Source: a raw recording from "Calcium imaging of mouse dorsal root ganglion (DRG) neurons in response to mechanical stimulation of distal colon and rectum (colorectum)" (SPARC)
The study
The authors image dorsal root ganglia (DRG) kept attached to the mouse colorectum ex vivo, in 32–34°C Krebs solution, to characterise how colorectal sensory neurons respond to mechanical and chemical stimuli and where they lie in the thoracolumbar and lumbosacral DRG.

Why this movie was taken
It is one of many recordings, collected ganglion by ganglion and stimulus by stimulus, and was not chosen for what it shows. L2 DRG, male mouse, 25.8 weeks, saline group. VGLUT2 sensory neurons express the calcium sensor GCaMP6f (brighter when calcium rises); widefield. The stimulus, read from the file name, is probably graded colorectal distension (steps from 15 to 60 mmHg); onset times are not recorded. Only a small share of a ganglion's neurons serve the colon. Top: fluorescence as deposited, reduced in size. Bottom: same field, aligned, each spot's rise over its baseline relative to its surroundings (black none, white 4%), lightly smoothed in space and time. It hides changes shared by the whole field; focus shifts, movement or drifting debris can light it up, and rings or crescents are probably dust on the optics. 175 frames, 0 to 34.8 s, one kept in 12, so brief events can be missed. The record's frame rate and pixel size don't fit this file; scale unknown.

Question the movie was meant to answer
Does calcium change in any cells of this ganglion during the recording, and if so where and when?

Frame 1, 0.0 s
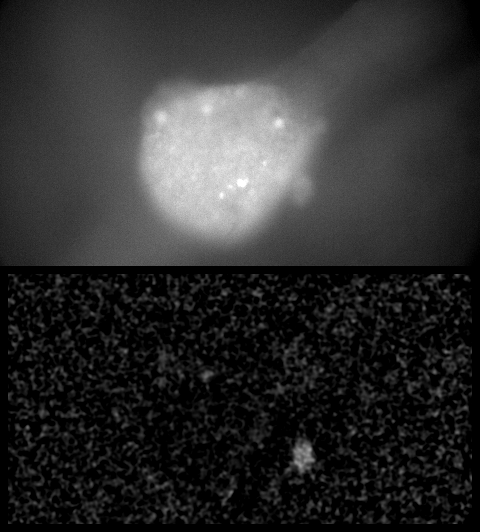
The ganglion houses the cell bodies of sensory neurons whose peripheral axons reach skin, muscle and viscera and whose central axons enter the spinal cord. At L2 few or none may serve the colorectum: tracing from the mouse distal colon labels mainly L6, fewer neurons in S1 and T13–L1, and does not list L2 (PMC11263295). Distension would be expected to open mechanosensitive channels in the colonic wall and set off spikes that travel to the ganglion; spikes invading a soma open voltage-gated calcium channels, and GCaMP6f in these VGLUT2 neurons brightens, then fades as calcium is cleared. The experiment asks which somata respond, probably to graded distension, though its timing is unknown.

At the start, most of the ganglion shows no local calcium rise: it glows diffusely from stacked, out-of-focus neurons. A few compact spots are bright in the raw fluorescence, which alone suggests strong sensor expression, high resting calcium, injured cells or autofluorescence, not firing. The exception is a small lobe at the ganglion's margin, about 2% above its baseline; bright spots near the opposite edge are faintly raised. The lobe is more than twice as wide as the bright spots, so it is more likely a tag of tissue or several cells than one soma. Raised calcium, a shifted or defocused free edge, or fluorescence still to be lost to bleaching could each lift it. Whether it decays like a calcium transient should help separate these.

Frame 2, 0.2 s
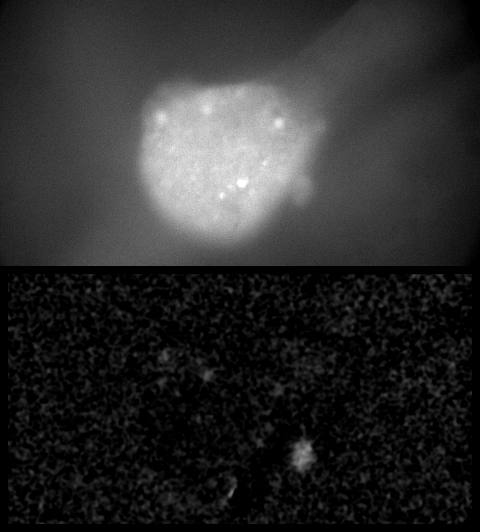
The marginal lobe holds its raised signal, with the same outline and nearly the same level as at the start, so its cells have neither cleared a calcium load nor visibly added to one. This says little yet: GCaMP6f in a large sensory soma usually takes several tenths of a second or longer to fade after a burst, and smoothing in time blurs anything faster. Sustained firing, the start of a slow decay, bleaching and a shifted or defocused edge all remain possible.

Elsewhere the ganglion's neurons stay at noise level. Several of the spots near the opposite edge that are bright in raw fluorescence are barely lifted together, while the ganglion has not moved and has just begun to dim as a whole. A shared loss of fluorescence under the light fits this better than several neurons firing at once. A thin crescent near the ganglion's far edge lies along a narrow dark line in the tissue, probably a strand, small vessel or cleft, and most likely marks a slight offset of that line, since a soma filling with calcium would brighten as a compact disc. No new neuron has clearly responded.

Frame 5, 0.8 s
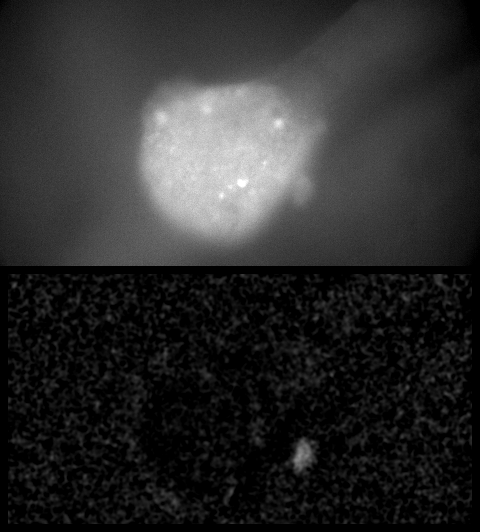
The marginal lobe stays raised over these 0.6 s while the fainter signals around it disappear. The lobe's signal has narrowed a little at the flanks, but its centre is almost as bright as before. If this is calcium, the load is being cleared slowly or renewed by continued spiking; a single brief spike would probably have faded further by now. The narrowing is too slight to call a decay.

The bright cells near the opposite edge sink to noise together, and the whole ganglion loses about 1.5% of its fluorescence in the same 0.6 s without shifting. A shared, steep first loss in tissue that stays put is what the sensor or autofluorescence does as it bleaches under newly applied light; neurons ending a burst would not all dim with their neighbours. The lobe dims in raw fluorescence too, but it still stands above its own reference, so either it has more still to lose than the surrounding tissue or its cells hold raised calcium. The thin crescent along the dark line weakens briefly. No other neuron responds.

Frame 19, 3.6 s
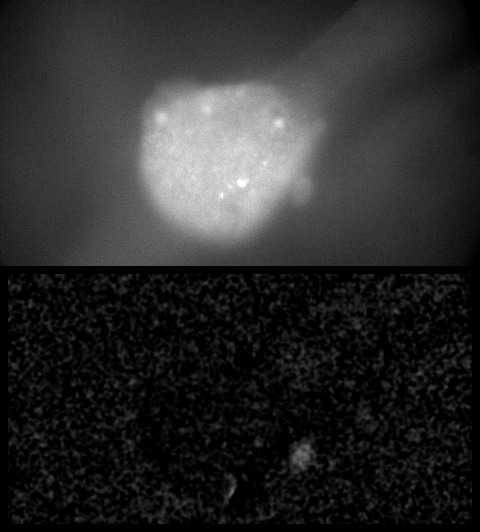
The marginal lobe is now losing its signal slowly. It holds up to about 1.2 s, then dims gradually over the next two seconds or so, leaving a weaker patch in the same place. If this is calcium, its cells are probably pumping and buffering it away after activity that began before the recording. A large sensory soma loaded by a train of spikes can take seconds to clear, because its volume is large and mitochondria take calcium up and return it slowly; continued weak firing could also stretch the decline. No rise was captured. The whole ganglion also keeps fading slowly while it holds its position, so deeper bleaching of the lobe than of the surrounding tissue would look much the same, and is now the simpler reading.

The thin crescent along the dark line strengthens again while the bright cells near the opposite edge stay at noise, so the two have different causes. No other neuron shows a lasting, soma-shaped rise, so no distension response is evident yet.

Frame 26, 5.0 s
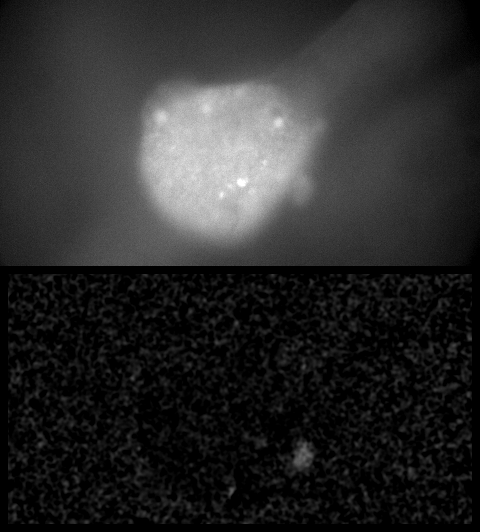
The ganglion and its attached nerve are pulled sideways, abruptly, between about 4.6 and 5.0 s, after holding still since the start. The nerve trunk and surrounding haze lose brightness in the same few tenths of a second, and the ganglion as a whole dims slightly. No neuron brightens, so this is mechanical rather than calcium. The ganglion is still tied to the colorectum, so a pull passed along the nerve as the gut is filled is a likely source, perhaps the first distension step; a gut contraction, bath flow or the stage could also do it.

The marginal lobe loses only a little more signal and keeps its place through the pull, so movement did not produce its elevation. Slow calcium clearance or bleaching both allow this. The thin crescent along the dark line is strongest just before the shift and weaker at 5.0 s, and the faint haze toward the nerve sinks at the same moment, as expected if both depend on tissue position. No soma responds.

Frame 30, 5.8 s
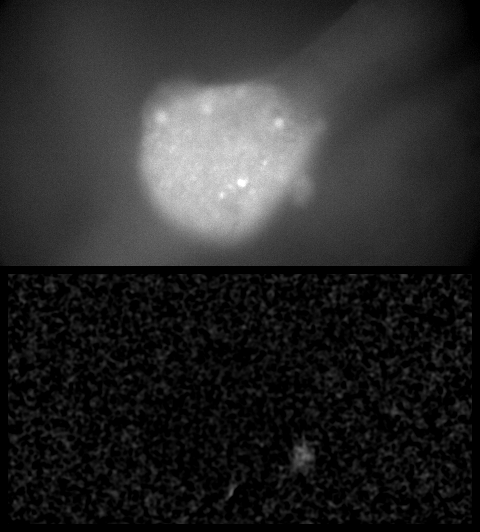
The ganglion stays displaced after the pull of the previous second, slipping part of the way back while the nerve trunk remains dimmer than before. A sustained offset suggests a maintained load on the attached tissue rather than a passing jolt, as a gut held at a raised pressure would give. If a distension step has begun, no soma in view has answered within its first second, when a colonic neuron would be expected to start filling with calcium.

The marginal lobe keeps its place and nearly its level, with edge and inner texture changing only as noise does. It does not jump with the displacement, so it is neither a response to the pull nor a simple result of it. Slow extrusion of an old calcium load, or bleaching, remains possible. The haze toward the nerve does not return while the tissue is displaced, and the thin crescent changes a little as the dark line settles into its new position. The remaining neurons stay at noise level.

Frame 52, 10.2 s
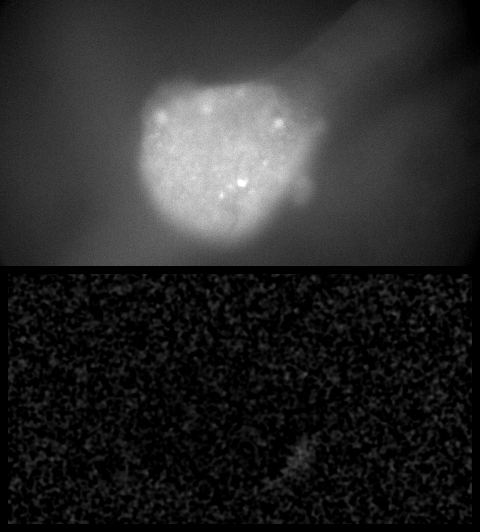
The ganglion and nerve are held displaced until about 9.6 s and then move back to where they lay at the start, with the nerve trunk regaining brightness by 9.8 s. The hold lasts about 5 s. In the related pelvic-nerve preparation, distension was given in 5-s steps of 15, 30, 45 and 60 mmHg (PMC6513768), so this is probably the mechanical trace of a first, low-pressure step. No soma brightens at its start, during it or after it.

The lobe's signal declines through the whole hold, from about 1.2% to 0.9% by 9.4 s, and is about 0.7% at 10.2 s, when it is smeared into a faint band along the ganglion's margin. Calcium in a soma should stay within its outline, so the band is best read as the tissue edge resettling after the return. The steady fall beneath it fits bleaching or very slow calcium clearance, not continued firing. The crescent fades between about 6 and 8 s as the narrow dark line, there from the start, takes up a slightly different position in the ganglion.

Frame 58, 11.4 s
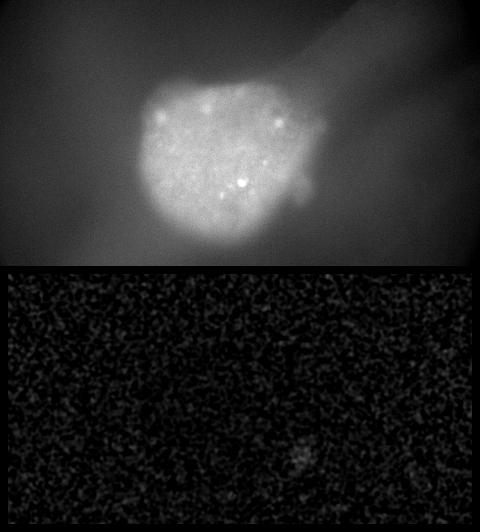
The ganglion and nerve rest in their original position until about 11.0 s and are then pulled again, in the same direction, with the trunk dimming between 11.0 and 11.4 s. The two pulls start a little over 6 s apart, about 5 s of hold and over 1 s of rest, which fits a programmed distension sequence better than a spontaneous contraction or bath flow. This would be a second pressure step, but the stimulus itself is not recorded. No soma brightens as it begins.

The band along the ganglion's edge has already withdrawn by 10.8 s, leaving the marginal lobe as a compact patch at about the same low level. A band that comes and goes within about a second without passing through any soma outline is best explained by the edge resettling. The lobe outlasts both the return and the new pull without a step in its level, so neither explains its signal; slow clearance of calcium or bleaching does. The other neurons stay at noise level.

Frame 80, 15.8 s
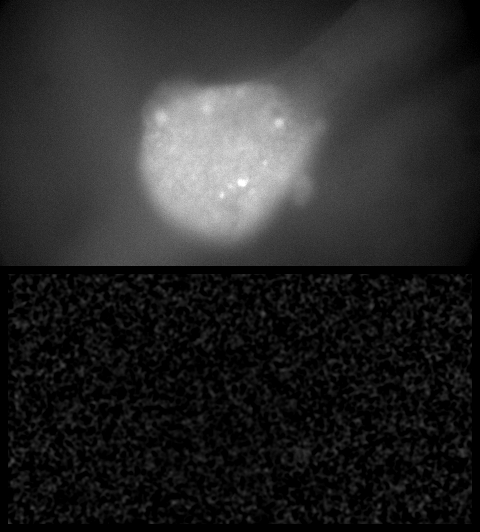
The ganglion is held in its displaced position through this interval, probably by the second distension step, and no soma takes up a calcium load. This silence is informative. In an L6 ganglion of the same study, distension recordings show somata brightening by 2–8% within about a second and staying bright for much of each 5-s step, whereas here no soma-sized spot gains more than about 0.25% over the rest before the pull. Any colonic neurons in view are either unexcited at this pressure or too deep or blurred to show.

The marginal lobe goes on fading in place, from about 0.7% to 0.45%. If this is calcium, its cells are still returning toward rest, and about 15 s is long for GCaMP6f after a brief burst, though possible after a long train of spikes. The lobe's fall has no captured onset and ignores both pulls, while the whole ganglion fades as well, so uneven bleaching is the simpler account. If the baseline is a typical level over the recording, a steady fade would bring the lobe to zero near mid-record whatever its cause.

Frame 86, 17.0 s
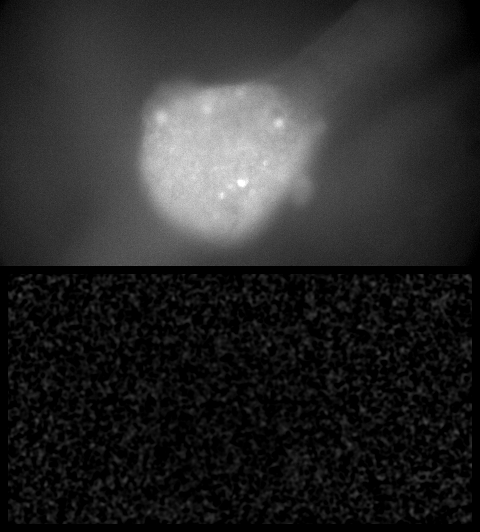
The ganglion and nerve are released at about 16.0 to 16.4 s and lie in their original position again, so this second displacement also lasted about 5 s. The trunk brightens as it returns, but no soma rises or falls with it. A neuron that had been firing through a distension step should now fade over about a second, and none does.

The marginal lobe keeps a trace that goes on sinking, from about 0.45% to 0.3%, close to the noise but not yet lost in it. No new calcium load appears in its cells. The zero in this map is probably the lobe's typical brightness over the recording, not a known resting calcium, so approaching it at mid-record says nothing about calcium by itself. What the lobe does next is more informative: settled calcium should stay flat or rise again with new spiking, while bleaching should carry it on down.

The other neurons stay at noise level, including those bright in raw fluorescence. A faint patch that appears at the end lies off the ganglion, where there are no somata to respond.

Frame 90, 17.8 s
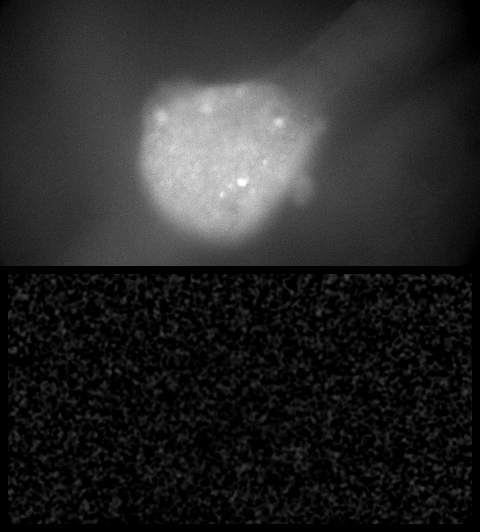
The ganglion and nerve are pulled a third time between about 17.4 and 17.8 s, and about twice as far as in the second pull. The start again follows the previous one by a little over 6 s, so the series now has a regular rhythm and a growing size, as stepwise filling of the colorectum to higher pressure would give. No soma takes up a visible calcium load as it begins, but only a few tenths of a second have passed, too little to rule out a response that is still building.

The lobe's cells keep a trace that is slightly clearer at 17.2 to 17.4 s and sinks back towards noise by 17.8 s. A new spike burst should give a fast rise followed by a slower fall within a soma outline, and this waver, which comes before the pull, is too weak and diffuse to count as one. The faint patch off the ganglion does not persist, as expected of noise. The cells bright in raw fluorescence also stay at baseline, so their brightness still says nothing about firing.

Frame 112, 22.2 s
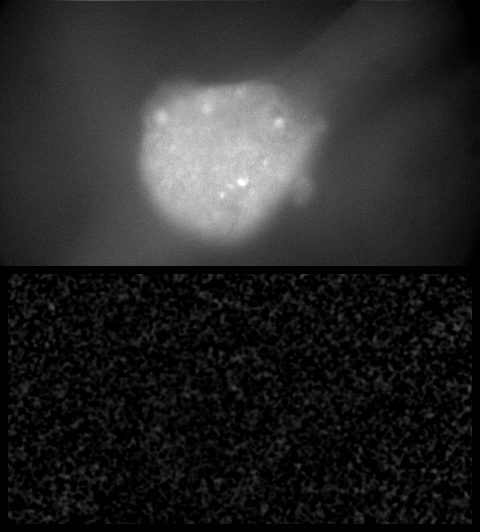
The ganglion is held displaced for these 4.4 s, probably by the third distension step, and no soma answers with a rise and plateau. If the pressures follow the usual 15, 30, 45, 60 mmHg order, this step is in the noxious range for the mouse colorectum, where high-threshold afferents fire (PMC6513768); the absence of a detectable response suggests that few or no such neurons lie in view. A faint glow along the ganglion's margin and the nerve's outer flank during the hold has no soma outline and fits displaced edges.

One small, blurred soma near the nerve-side margin becomes just visible from about 18 s, at roughly 0.4%. It has been gaining slowly on its neighbours since the start, chiefly because it fades less than they do, so this is not a step-locked calcium rise; a weak gain of calcium or slow refocusing could add to it.

The lobe's cells lose their last trace and reach noise level at about 20–22 s, with nothing re-exciting them. Cells bright in raw fluorescence also stay at baseline.

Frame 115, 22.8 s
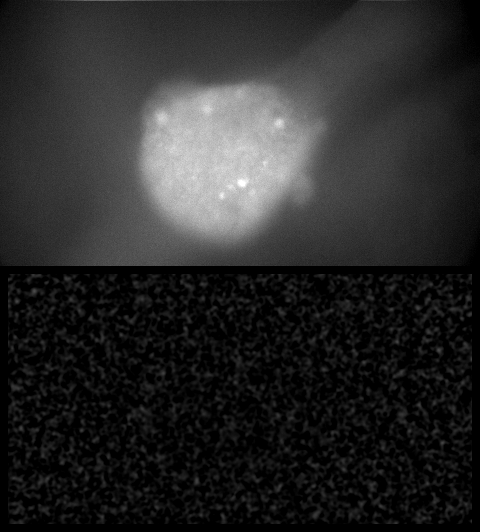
The ganglion and nerve are released between about 22.4 and 22.8 s, ending a third displacement that again lasted about 5 s. The trunk regains its brightness as it slides back. No soma fades with the release, as one driven through the step would have begun to do, so there is still no sign of a neuron that followed the pull.

A very faint arc along the ganglion's margin on the side away from the lobe is still there at 22.6 s and gone by 22.8 s, together with the displacement. A neuron filling with calcium should brighten as a compact soma and, with GCaMP6f, usually fade over several tenths of a second or more, so the arc marks the shifted tissue edge. The lobe's cells stay at noise level, and the cells bright in raw fluorescence do not rise above their baseline.

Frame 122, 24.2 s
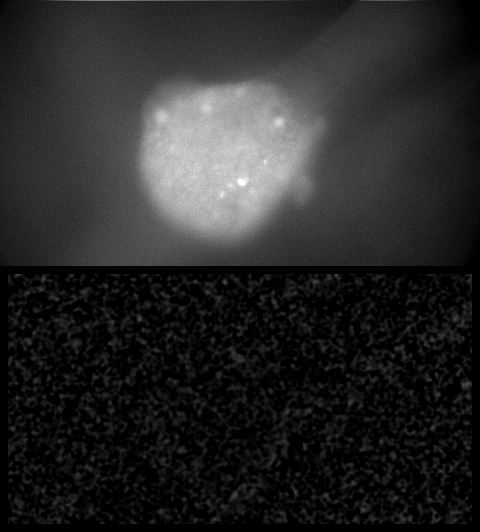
The ganglion rests in its original position until 24.0 s and by 24.2 s has been pulled abruptly again, further than in any earlier pull though by well under 1% of its own width. The bright cells shift together, and a faint, broken band appears along the ganglion's edge beside the lobe. Calcium entering a neuron would fill a compact soma and leave its neighbours in place, so the band is a shifted edge.

This fourth pull follows the third by about 6.4 s, as the others followed each other. Four pulls of growing size, the completed ones lasting about 5 s each, match a four-step distension series in number, duration and order, so they probably do time the stimulus: steps beginning near 4.8, 11.1, 17.6 and 24.1 s. A spontaneous contraction or bath flow would be unlikely to keep this rhythm. The lobe's cells show no distinct rise of their own, and no soma has yet followed the new step.

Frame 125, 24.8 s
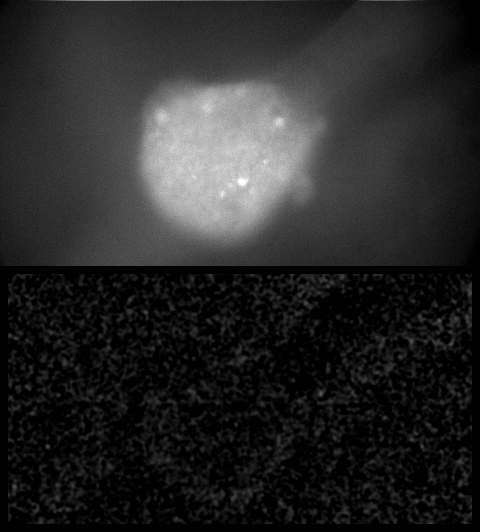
The ganglion and its attached nerve are now held at the new, largest displacement, probably by the highest pressure step, while no soma takes up a detectable calcium load. From 24.4 s the nerve trunk loses signal along its length where it leaves the ganglion, and the tissue along its outer flank rises faintly; both persist at 24.8 s. Firing axons that express GCaMP6f would brighten, if anything, so a paired loss and gain fits a trunk shifting sideways or refocusing. A faint arc along the ganglion's opposite margin and a tiny spot near its pointed corner by the nerve, strongest around 24.6 s, also lie at edges, where movement shows most.

The trunk dims more than in the earlier pulls, as expected of a stronger tug through the attached tissue. The lobe drops below the level of the surrounding noise, so its slow fall has carried it past its reference. A neuron responding to strong distension should be brightening by now, and none is.

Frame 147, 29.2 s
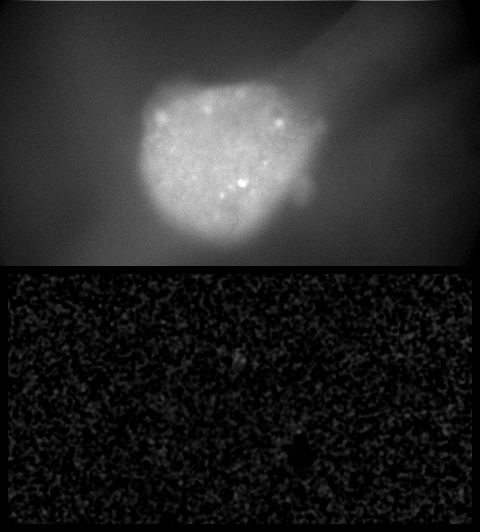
The fourth pull is held throughout and released sharply between 29.0 and 29.2 s, again about 5 s after it began. The trunk stays below baseline with a raised flank, and a band beside the lobe strengthens until near the release; by 29.2 s all are gone and the bright cells have shifted back together. This was probably the 60-mmHg step, and it passes without a soma that rises at its start or falls at its end.

The lobe is now a compact patch darker than the surrounding noise and stays so when the tissue returns to its starting position. Compared at that same position, it has lost about 12% of its fluorescence since the start, and the ganglion about 6%, with the two falling largely in step. A shared fade, deeper in the lobe, is what uneven bleaching produces; calcium clearance would not need to follow the ganglion.

The faint patch at the blurred soma near the nerve-side margin strengthens slightly, to about 0.7%, and does not change at the release. That rules out the displacement itself as its cause, but a slow creep that ignores the end of the step is not a distension response either.

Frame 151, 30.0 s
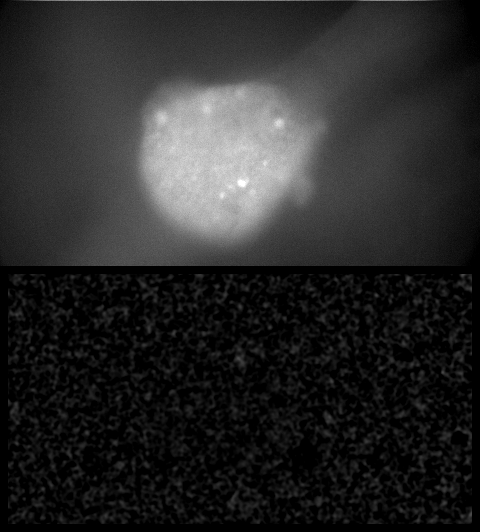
The ganglion lies still at its original position over these 0.8 s, the fourth pull over, and no soma shows the falling tail that a neuron driven by strong distension would leave. In an L6 ganglion of the same study, responding somata dim within one to two seconds of a step ending, so a tail should still be visible here.

The faint patch at the blurred soma near the nerve-side margin persists at about 0.7%, varying only with the noise. If this is one neuron, it is neither clearing calcium nor gaining it measurably. Because the tissue is back where it began, a leftover displacement from the pull is unlikely, though a slow change of focus is not excluded.

The lobe's cells stay below their reference level with no real return, so no calcium is re-entering them. A faint streak near the far edge, along the narrow dark line, comes and goes, and more likely marks a slight shift of that line than a soma firing.

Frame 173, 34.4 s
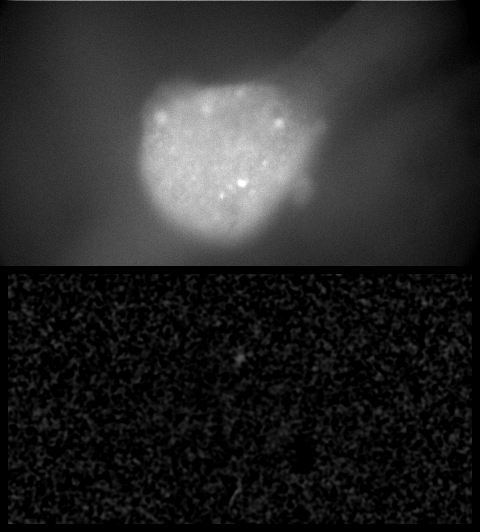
One neuron near the nerve-side margin may be holding slightly raised calcium: a small patch at its blurred soma persists through these 4.4 s and climbs to about 1% by 34 s. The soma now brightens by about half a percent in raw fluorescence too, while the ganglion around it stays level, so slower bleaching than its neighbours cannot be the whole cause. Weak, steady spiking could lift GCaMP6f this gradually, but a burst driven by distension would have risen at one of the pulls and faded after it, and the creep began long before the last release and continues after it. Slow refocusing of this out-of-focus cell explains it equally well.

The tissue stays at its original position, with no further pull, so the distension series is probably over and no late or rebound response follows it. The lobe's cells remain below their reference level as a steady dark patch, and their raw fluorescence has almost stopped falling, as the ganglion's has. The crescent along the dark line reappears by 33.6 s without a soma shape, pointing to a small shift or refocusing there.

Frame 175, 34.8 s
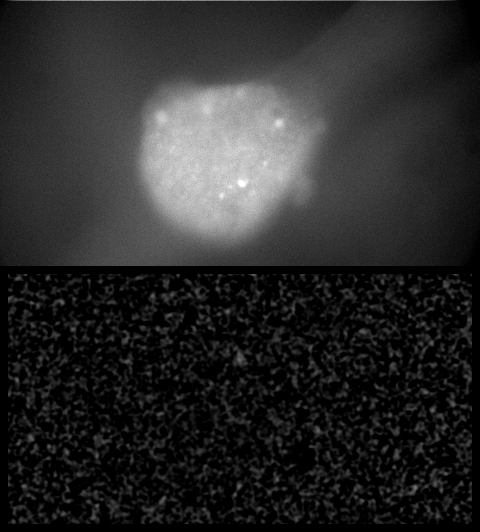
The ganglion ends the recording quiet, with no soma taking up a new calcium load. The blurred neuron near the nerve-side margin keeps its slight elevation to the last frame, though it is harder to pick out at 34.8 s, when noise rises across the whole field, even off the tissue, probably because time-smoothing has fewer frames to average at the end. For the same reason, the lobe's shallower deficit does not show its calcium recovering, and the crescent's disappearance may be only the noise hiding it.

Over the recording the gut probably pulled on the ganglion four times, for about 5 s each from near 4.8, 11.1, 17.6 and 24.1 s, with growing strength, and no soma rose and fell with any of these steps. Two places changed slowly instead: the lobe fell from above to below its reference, roughly in step with a shallower fading of the whole ganglion, and one soma crept up. Bleaching explains the first best; refocusing, slower bleaching or a weak calcium gain could explain the second. Very brief events, and neurons too deep or blurred, could have been missed, so this cannot show that the ganglion lacks colonic neurons, but such silence is what a level with few or none would give.

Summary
The ganglion houses sensory neuron somata, of which few or none at L2 are expected to serve the colorectum: tracing from the mouse distal colon labels mainly L6, fewer cells in S1 and T13–L1, and does not list L2 (PMC11263295). Spikes from colonic endings should open voltage-gated calcium channels in the soma, so GCaMP6f would brighten quickly and then fade as calcium is cleared.

The clearest event is mechanical. The ganglion and nerve are pulled sideways four times, from about 4.8 to 9.7, 11.1 to 16.2, 17.6 to 22.6 and 24.1 to 29.1 s, further from the second to the fourth pull, and return each time. Number, duration and order fit 5-s distension steps of 15, 30, 45 and 60 mmHg (protocol in PMC6513768). A second distension recording of this ganglion shows the same four pulls, whereas a mucosal-shear recording shows one long one.

No soma followed these steps. A small lobe at the ganglion's margin began about 2% above its reference, faded smoothly to noise by about 20–22 s and lay below its reference from about 25 s. A blurred soma near the nerve-side margin became faintly visible from about 18 s and crept to about 1%. Spots bright in raw fluorescence dimmed with the tissue in the first second and gave no transient.

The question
Probably not: no cell shows a calcium change that can be tied to the stimulus. Inside the ganglion no soma-sized spot gained more than about 0.4% at any step, and the largest gains lay beside moving edges; in an L6 ganglion of the same study, somata rose 2–8% with successive steps. Two places change locally: the lobe (raised at 0.0 s, weaker at 5.8 s, at noise by 22 s, dark at 34.8 s) and the nerve-side soma (from about 18 s to the end). Neither follows the steps. Signals along the margin and nerve, strongest from 24.2 to 29.0 s, are movement. Skipped frames, deep neurons and blur could hide weak or brief responses, so the movie does not prove that no colonic neuron lies here.

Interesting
1. The tissue itself probably reports the stimulus. The four growing 5-s pulls are very likely distension steps passed along the attached nerve; that the pulls are distension is an inference, with high confidence. Recording colonic pressure with the video would confirm it.

2. The lobe loses about 13% of its fluorescence and the ganglion about 6%, largely in step, measured at the same tissue position. Other recordings of this ganglion, including shear, show a smaller one-way fall of the lobe. I favour uneven bleaching, with moderate confidence; a calcium-insensitive fluorophore alongside GCaMP would test it.

3. One blurred soma creeps upward through pulls and releases alike, and does so again in the shear recording with the same layer label, but not in the other layer. That argues against a distension response and for focus or bleaching, though weak steady firing is possible. Volumetric imaging with tetrodotoxin and retrograde labelling from the colon would show whether it is a spiking colonic neuron.

